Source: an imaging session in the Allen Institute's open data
# One grating, a ring of responses: visual cortex in a mouse learning to wait

In this mouse, the same vertical grating on the screen did not always excite the same neurons. One group of cells answered it for several seconds. Then, usually as the mouse shifted on its wheel, another group took over. Over an hour these groups traced a closed ring of activity patterns, while each horizontal grating kept its own cells throughout. The likely cause is sideways eye movement, which slides vertical stripes across the retina and leaves horizontal ones in place. The mouse was being rewarded for noticing changes, yet it ignored these handovers in its own visual cortex.

The session holds a second surprise. When the mouse sat still, average activity surged again a third of a second after the grating had disappeared, climbing as high as the grating itself had driven it.

## The circuit and the task

Primary visual cortex receives the retinal image through the thalamus, mainly in layer 4, and passes it up to layers 2 and 3. Many of its neurons prefer one orientation. Those called simple cells also need the light and dark stripes to fall in particular places, a property known as spatial phase. Complex cells respond wherever the stripes fall.

The mouse, a 14-week-old female, made the fast calcium indicator jGCaMP8s in excitatory and inhibitory neurons alike, concentrated in their cell bodies. The two classes cannot be told apart here. The recording followed 2,784 neurons in a patch 400 µm wide, in eight planes from 31 to 323 µm deep, about 9.5 times a second. Activity is given as percentage change in fluorescence (ΔF/F). A trace of screen light in the images marked each flash and fixed the timing, and was then subtracted.

This was an early stage of training in change detection. A grating appeared for 250 ms every 750 ms, and a lick just after a switch between vertical and horizontal earned water. Which was which is taken from the usual convention for the logged angles. Each orientation came in two versions, half a turn apart, which behaved as contrast reversals of each other: light stripes where the other had dark.

The mouse understood the task but was impatient. In the first 40 minutes it caught 70 of 83 changes, with a median reaction time of 0.45 s, but it cut short 84% of trials by licking early. After a wait of at least 3 s, an ordinary repeat drew a lick 34% of the time. It then lost interest, and in the last 12 minutes it sat mostly still and caught only 8 of 71 changes.

## Vertical stripes move the population around a ring

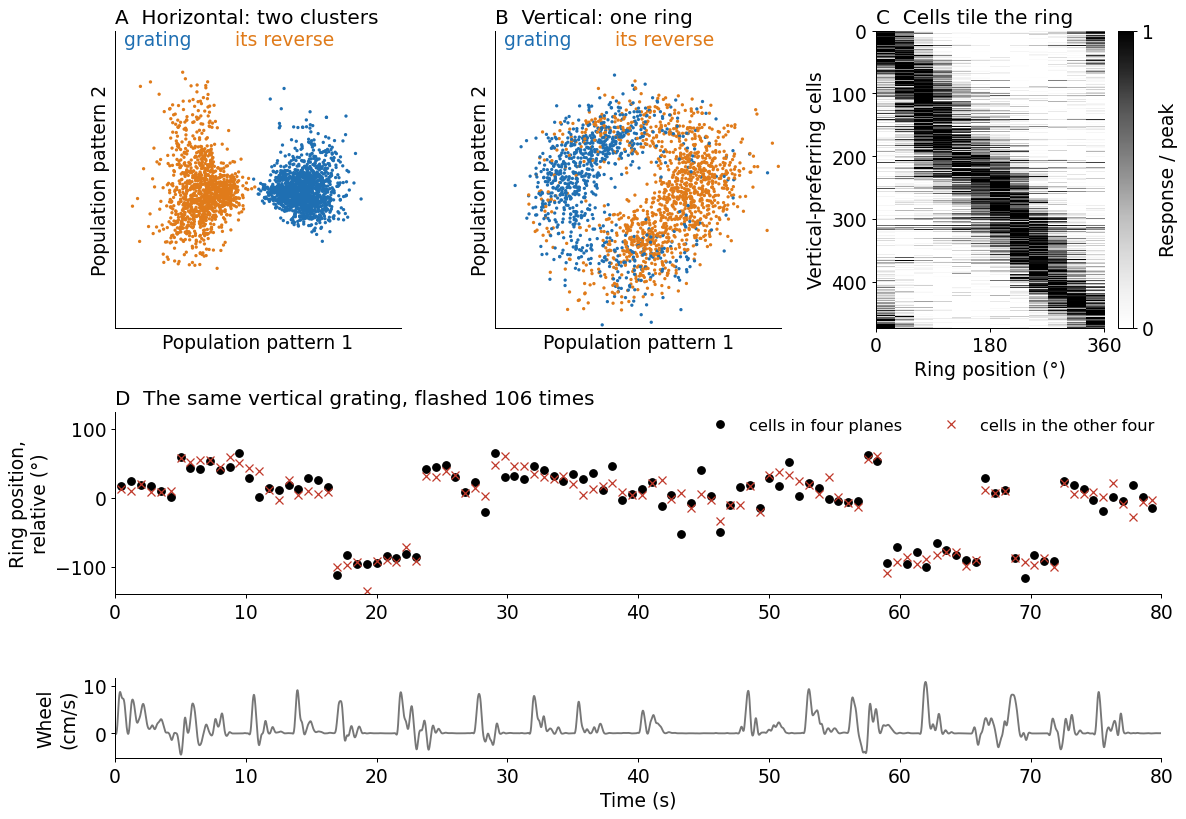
Each dot in panels A and B is the response of the population to one flash. The two horizontal gratings produced two separate clusters, and the cells distinguished them on every held-out flash. The two vertical gratings produced a single hollow ring. Each grating favoured one side of it but could land anywhere. Individual cells covered limited arcs, and together they tiled the circle (panel C).

Position on the ring was shared across the imaged depths. Cells in four planes and different cells in the other four agreed on it to a median of 10° out of 360°, against about 90° when their flashes were mismatched in time. The population typically held a position for several flashes and then jumped (panel D). Jumps of more than 60° occurred between 0.8% of successive flashes when the wheel was still and 21% when it was moving, so most movements passed without one.

The more the mouse moved, the less these cells revealed about which vertical grating was on the screen. They identified it on 92% of flashes during the late stillness, on 80% over the working period as a whole and on 52%, close to chance, during running. They still distinguished vertical from horizontal on 99.9% of all flashes.

No eye measurements were available, so the cause is an inference, but it fits. Head-fixed mice make mainly horizontal saccades, averaging about 12°, when they attempt to turn the head (Meyer and colleagues, Current Biology, 2020). In the published version of this task, one light and one dark stripe together span 25° (Garrett and colleagues, eLife, 2020). One ordinary saccade would thus be enough to swap light for dark and carry the population halfway round the ring. The jumps here were spread fairly evenly from 60° to 180°, which would require eye movements of varied size. Movement of the brain, arousal or slow drift would not readily explain a closed circle that appears for only one orientation. If this reading is right, separate sets of cells agree on eye position, within one stripe cycle, to about a degree.

## A grating's disappearance excites the cells that prefer its reverse

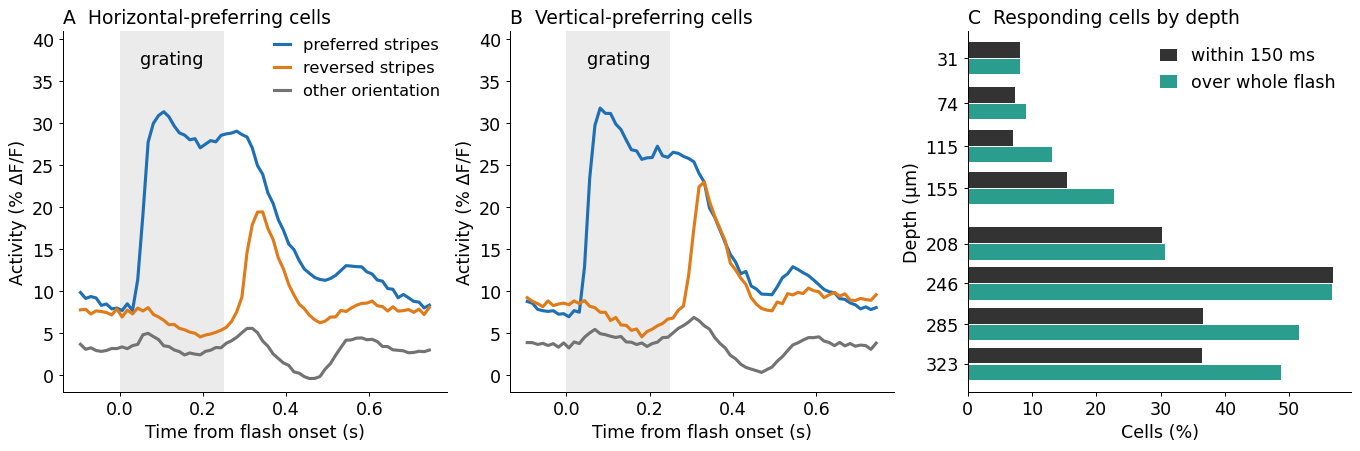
In all, 785 neurons (28%) responded quickly, rising by at least 5% ΔF/F within about 150 ms of their best stimulus. Most of these tuned cells behaved like simple cells. For 88%, reversed stripes evoked less than a quarter of the preferred response, and only 5% kept more than half. Activity left over from the previous flash flatters this contrast, and with the other orientation as the baseline the 88% becomes 73%. For vertical-preferring cells, reversed means the opposite side of the ring, as judged from cells in other planes. An average that ignored the ring would make many of them look indifferent to stripe position.

Reversed stripes did little to a cell while they were on, then excited it when they vanished. The slight sag beforehand (panels A and B) is probably the previous response fading, since it was absent on the first flash of a new grating. The offset response appeared in 55% of tuned cells. Across all tuned cells its median was 6.3% ΔF/F, about half the onset response, against 0.5% after the other orientation. It was also just as quick, reaching half height 51 ms after the grating ended, compared with 54 ms after the preferred grating began. Every flash thus sent two messages through the cortex: the pattern, and 250 ms later its negative.

The probable mechanism is the classical one. When a dark stripe returns to grey, that part of the retina brightens, much as if a light stripe had appeared. The matching delays suggest that both responses use the same pathway from the thalamus.

Tuned cells were commoner in the deeper planes (panel C). They made up 10% of neurons from 31 to 155 µm, 30% at 208 µm, 56% at 246 µm and 36% below that. The peak at 246 µm belongs to the fastest responses. Over the whole flash, 35% of all cells responded, including 16% in the upper planes and about half at every depth from 246 µm down. The upper planes were about as free of noise as the 246 µm plane, so their low share is unlikely to be a failure of detection. The rise may mark the approach to the thalamic input layer, although layer boundaries were not confirmed. Upper cells may simply need stimuli other than these coarse gratings.

## In stillness, most neurons rebound in the blank

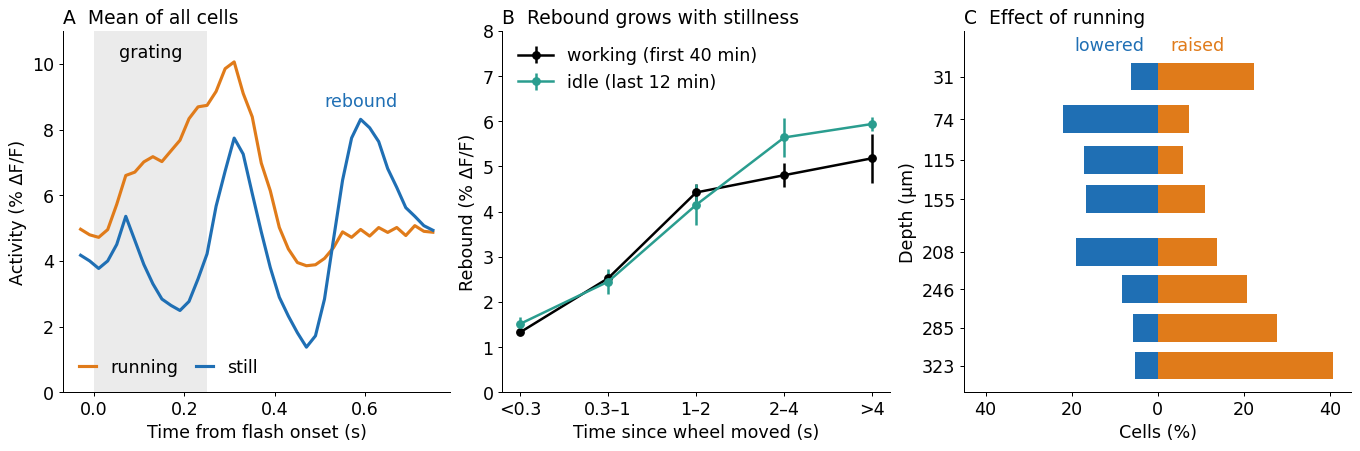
When the mouse was still, average activity peaked three times per flash (panel A). A small peak came at onset and a larger one at offset. Activity then fell to a trough at 0.47 s and rebounded at 0.59 s to just above the offset peak, with the screen blank. The rise from trough to rebound averaged 5.8% ΔF/F, compared with less than 1% during running, and 58% of neurons took part. About half of the rise was recovery from the trough, and the rest overshot the level before the flash.

The rebound differed from the offset response in caring little about the stimulus. It was as large in cells without a fast grating response (5.5%) as in tuned cells (5.7%). The two horizontal gratings recruited unrelated cells at onset (correlation across cells 0.03) but largely the same cells in the rebound (0.80). It was not merely background glow from surrounding fibres, since 80% of cell bodies brightened more than their surroundings.

Its size grew with time since the last movement (panel B). The rebound was about 1% ΔF/F within 0.3 s of a wheel movement, 4% after 1 to 2 s, and nearly 6% after more than 4 s. It followed nearly the same curve while the mouse was working and after it had given up. The circuit slipped into this mode within a couple of seconds, even in the pauses between licks.

The last two peaks were 0.28 s apart, equivalent to 3 to 4 Hz. Familiar stimuli are known to evoke oscillations near 5 Hz in mouse visual cortex (Gao and colleagues, Journal of Neuroscience, 2021), and the rebound may be one cycle of a related rhythm. A plausible guess is that inhibition silences the loop between thalamus and cortex, which then fires on release, and that arousal prevents this. Because every flash had the same length, the session cannot show whether onset or offset starts the clock, or whether familiarity matters.

## Running strengthens tuned responses but quiets some upper cells

Horizontal-preferring cells give the cleanest view of running, because their stimulus stayed stable. In these 312 cells, running doubled the mean response to the preferred grating, from 12% to 24% ΔF/F. The response more than doubled in 48% of them, but fell by more than half in about one in eight. Interest in the task had no comparable effect. In the still mouse, on repeats that drew no lick, the response was 12% both during work and after work had stopped.

Across all neurons and the whole flash cycle, running pushed cells in both directions (panel C). With slow drift and licking allowed for, 13% of cells fell by at least 3% ΔF/F in both halves of the session and 19% rose by as much. Chance would give about 1% in each direction. Which group was larger depended on the still periods used for comparison, but the trend with depth did not. From 74 to 208 µm, lowered cells outnumbered raised ones (18% against 10%). Deeper down the balance reversed, reaching 5% against 41% at 323 µm. The few cells at 31 µm were also more often raised.

Running therefore concentrated activity into the time of the stimulus and into the cells tuned to it. Other work shows that locomotion recruits several classes of inhibitory neuron during visual stimulation, as well as raising excitatory responses (Pakan and colleagues, eLife, 2016). Stronger drive with stronger inhibition could produce this mixture. Loss of the rebound may contribute too, since cells with larger rebounds tended to be lowered more, though only weakly (correlation about −0.2). Small shifts of focus during running could account for some individual cells.

## Changes stand out even when the mouse lets them pass

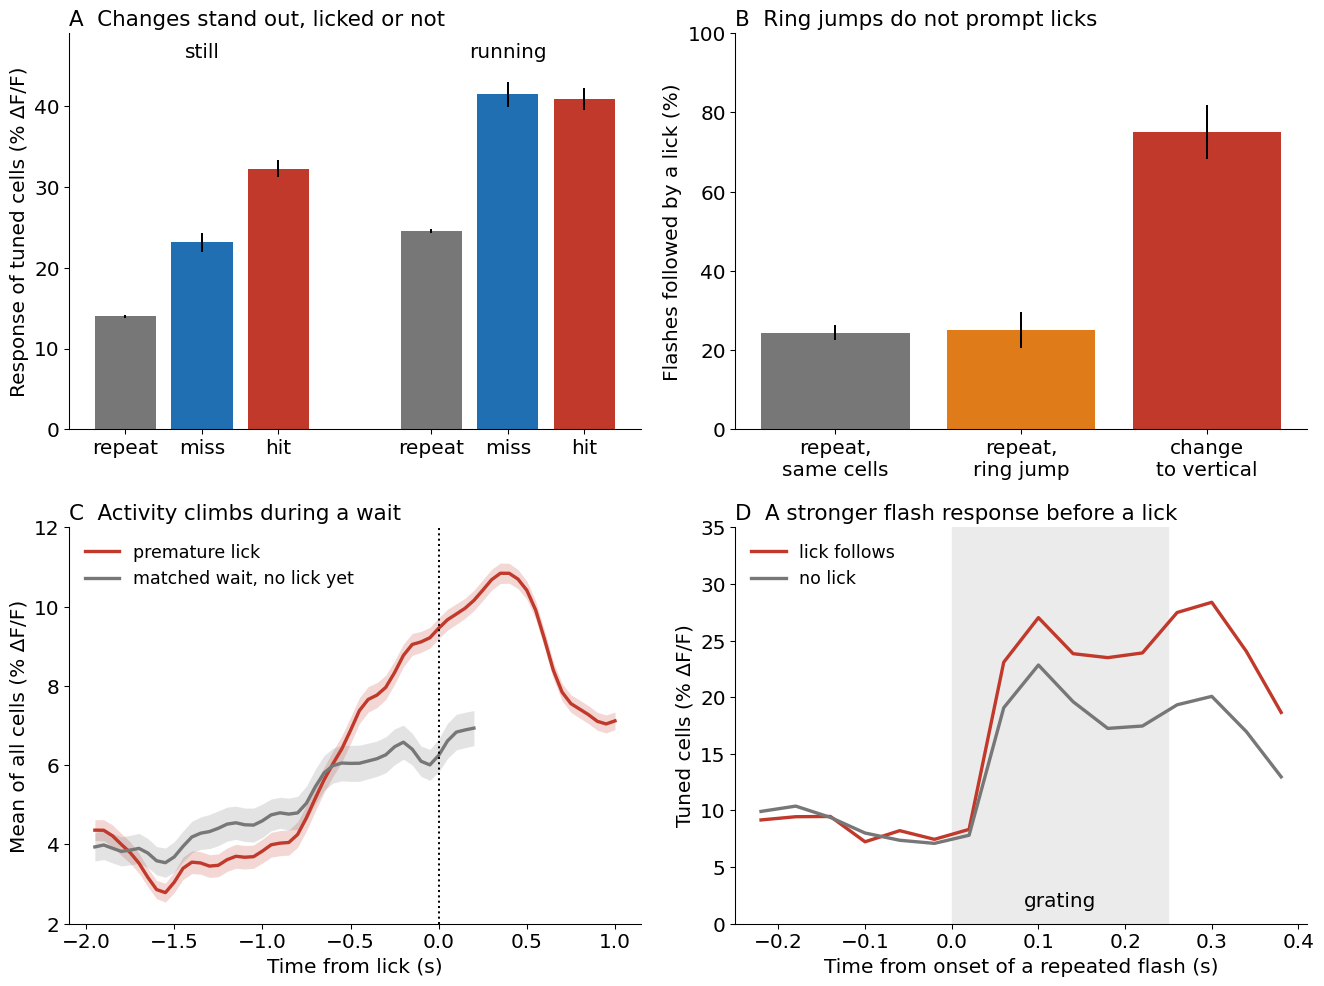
Tuned cells answered the first flash of a new orientation with a rise of 32% ΔF/F. By the second flash the rise had dropped to 17%, and it stayed near 19% however long the grating repeated. Repeats started from a higher baseline, so the level reached fell less, from 35% to 27%. Either way, adaptation was complete after one presentation. Depression of recently used synapses, or recruited inhibition, would be enough to explain this without any prediction by the cortex.

Missed changes were not failures to represent the stimulus. The population reported the new orientation correctly on every miss. During running, 18 misses evoked the same response as 25 hits, 41% ΔF/F, against about 25% for repeats (panel A).

In the still mouse, hits did evoke more than misses, 32% against 23%, with repeats at 14%. Most of those misses came after the mouse had given up. The gap persisted within the final 17 minutes, but it was smaller in the first 150 ms of the response (27% against 25%) and widened nearer the lick. Most misses probably reflected a loss of motivation.

## The mouse ignores jumps around the ring

A ring jump is a natural test of what counts as a change. Different cortical cells become active, although the screen shows the same grating. An animal that licked whenever new cells fired should be fooled.

This one was not (panel B). While working, it licked after 23 of 92 jumps (25%) and after 142 of 581 vertical repeats without a jump (24%). Real changes to vertical drew licks on 30 of 40 occasions. Even jumps of more than 120°, which replace most of the active cells, drew licks only 24% of the time. Jumps also had no evident effect after longer waits, though such cases were few and a small effect could have been missed.

In the cortex, too, a jump looked more like a repeat than a change. With the wheel moving, tuned cells gave 24% ΔF/F to an ordinary vertical repeat, 27% after a jump and 40% after a real change. Newly recruited cells thus behaved as though they were already mostly adapted.

The simplest explanation is that they had not been resting. Cells that prefer the reversed stripes fire each time the grating disappears. At the end of the preceding flash, cells about to be recruited by a jump stood at 14% ΔF/F, against 4% for those about to be recruited by a real change. Adaptation might also be shared among cells with the same orientation preference, or a signal accompanying each saccade might damp the next response. Any of these would help a downstream area detect real changes without being misled by the eyes, and these data cannot separate them.

## A stronger response to a repeat precedes a lurch and a lick

Between about 26 and 40 minutes, the mouse fell into a rhythm of pausing, lurching and licking every 4.3 s or so. The whole population rose and fell with nearly the same period, 4.5 s.

Before 193 premature licks made from rest, average activity climbed by 3.1% ΔF/F over roughly three quarters of a second, before the wheel had moved (panel C). This looks like a decision building up, but up to half of the climb (1.6%) also occurred in matched waits that had not yet ended in a lick. Activity in the last 0.2 s before a flash gave some warning of whether that flash would draw a lick. It scored 0.66 on a scale where 0.5 is chance and 1 is perfect, but only 0.55 once waiting time and other circumstances were allowed for.

The response to the flash itself scored 0.69. With the wheel still throughout the flash, tuned cells gave 17.6% ΔF/F to 130 repeats that drew a lick and 12.5% to 311 that did not (panel D). The difference was present in the first 150 ms, well ahead of the lick at about 520 ms. It was absent on the preceding flash, and it held after allowing for waiting time and baseline activity. Cells without a fast grating response differed by only 0.5% ΔF/F.

The larger response was not specific to licking, however. Nine in ten of these licks came just after a lurch of the wheel, which began about 420 ms after flash onset. On 18 occasions when the mouse started to move without licking, the flash just before had evoked an equally large response, 20% ΔF/F against 11% when it stayed still.

A mouse that is about to move may therefore already have turned up the gain of its visual cortex. Alternatively, a chance surge in the visual response may sometimes pass for a change and trigger the action. Two observations argue against a simple threshold on response size. Ring jumps enlarged responses slightly without adding licks, and the late misses evoked larger responses than these premature licks did. If response size guides this mouse, it does so against a criterion that shifts with movement and motivation.

## What one session can say

These measurements come from one patch of cortex, in one mouse, on one day, so they do not show what training changed. They do show that the identity of the responding cells, the strength of their response and the activity in the blank all varied with what the body had just done or was about to do. Orientation, the feature that earned water, remained readable through all of it.

